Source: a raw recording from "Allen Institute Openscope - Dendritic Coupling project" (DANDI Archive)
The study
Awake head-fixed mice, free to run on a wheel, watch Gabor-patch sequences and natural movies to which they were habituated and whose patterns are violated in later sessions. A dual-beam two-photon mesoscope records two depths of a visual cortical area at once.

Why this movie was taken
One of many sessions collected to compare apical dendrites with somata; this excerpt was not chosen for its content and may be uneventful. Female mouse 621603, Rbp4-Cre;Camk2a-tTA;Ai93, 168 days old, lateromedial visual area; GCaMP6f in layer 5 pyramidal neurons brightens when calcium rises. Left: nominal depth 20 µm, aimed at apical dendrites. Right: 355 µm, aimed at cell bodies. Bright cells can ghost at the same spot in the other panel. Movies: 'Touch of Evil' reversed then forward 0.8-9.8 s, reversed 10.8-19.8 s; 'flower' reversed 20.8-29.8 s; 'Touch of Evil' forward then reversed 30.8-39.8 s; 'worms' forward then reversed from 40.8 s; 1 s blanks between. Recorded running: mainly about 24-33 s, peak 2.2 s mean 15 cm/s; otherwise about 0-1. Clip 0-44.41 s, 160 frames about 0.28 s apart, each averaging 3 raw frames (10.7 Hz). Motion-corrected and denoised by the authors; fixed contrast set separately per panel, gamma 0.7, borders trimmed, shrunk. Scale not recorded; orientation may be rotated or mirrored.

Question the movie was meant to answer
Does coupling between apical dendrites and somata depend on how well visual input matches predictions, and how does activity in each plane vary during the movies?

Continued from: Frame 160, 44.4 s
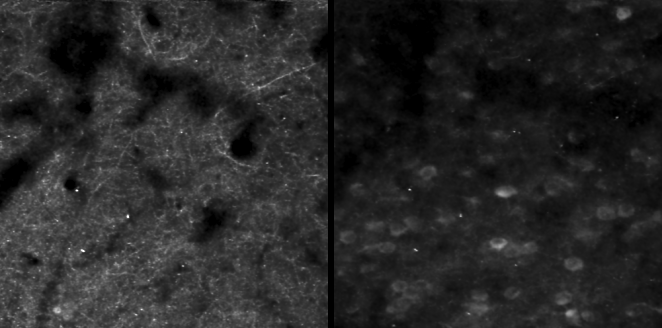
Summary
Layer 5 pyramidal neurons link a deep soma to a layer 1 tuft, where feedback and local excitation can interact with back-propagating spikes. Here most cells and branches were quiet at any moment, and small groups took turns. With the mouse nearly still, isolated events gave way to co-activations at 11.7 and 13.4–14.0 s. An upper long tuft branch loaded twice (2.8–3.9 and 21.8 s); a different horizontal dendrite loaded at 14.8–15.4 s. One neuron, showing radiating dendrites at 19.3 s, burst strongly at 19.8 s and again from 29.6 s. Both times the same Y-shaped tuft fork was loaded (19.6–20.7 and 28.2–29.9 s). Somatic recruitment broadened at 24.6 s about when running began, but most somata soon dimmed while tuft segments lit in successive sets from 25.1 to about 27 s. Another soma burst at 27.4 s. The tuft was again strong at 31.8–32.4 s as most, not all, deep cells wound down. Co-activations recurred at 36.0–36.3 and 40.8 s with little running, before cells returned to firing in turn by 44.4 s.

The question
The movie answers this partly: it describes how each plane varied, but not whether coupling depends on prediction. Somata and tuft segments rose together at 11.7, 14.0, 14.8, 19.6–19.8, 28.2–28.5, 36.3 and 40.8 s. Tuft events without a comparable somatic burst came at 21.8, 26.8 and 42.2–42.5 s, and somata fired with little tuft activity near 16.5 and 43.6 s. Coincidence could reflect true coupling or shared drive. In primary visual cortex, about 40% of somatic events fade before reaching the tuft but only 1.4% of tuft events lack a somatic one, and neither visual stimulation nor locomotion changes the coupling [PMC6974354]. Tuft-only events here therefore probably come mostly from parents outside the plane, though that was not measured in this area. Reversed playback is the pattern violation in these movies, and every movie shown had a reversed part. There is no forward-only presentation to compare, each clip and order appears once, and running spans several changes. Traced soma–tuft pairs and repeated forward and reversed trials would be needed.

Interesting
1. *A possible soma–tuft pair.* The fork, a smaller branched segment and a beaded cluster lit together in two separate episodes, both with the 19.8 s burster and its partner soma (correlations about 0.83 and 0.85 with the fork). Smaller reloads at 20.7, 29.9 and 30.7 s also matched the burster. The partner fired alone in the first second with the fork dark, which favours the burster, though somatic events can fail to reach the tuft. Confidence is moderate that one of the two is the parent, low for which: there are only two episodes, the fork lies well to the side, and it rose ahead of both somata at 28.2 s. Test by tracing a z-stack, single-cell filling and correlation over the full session.

2. *Mostly tuft-wide calcium.* The fork's two arms and stem rose and fell nearly together throughout (correlations 0.94–0.97), like sibling branches of single layer 5 cells in other work (mean 0.92) [PMC6974354]. Small differences remained, such as the right arm reloading at 29.0 s and the left arm at 29.9 s. Confidence is high for the shared time course, low that the differences are local dendritic events. Test with sparse labelling, faster imaging and local NMDA-receptor block.

3. *A cell with a bright resting signal.* The elongated soma stays brighter than most neighbours through rest and running, yet it burst at 8.4, 11.2–12.0 and 27.4 s and returned to almost the same level each time. High expression or a high resting calcium level explains this more easily than tonic firing. Confidence is high for the stable floor, low for the cause. Test with targeted electrical recording and a calcium-independent red marker.

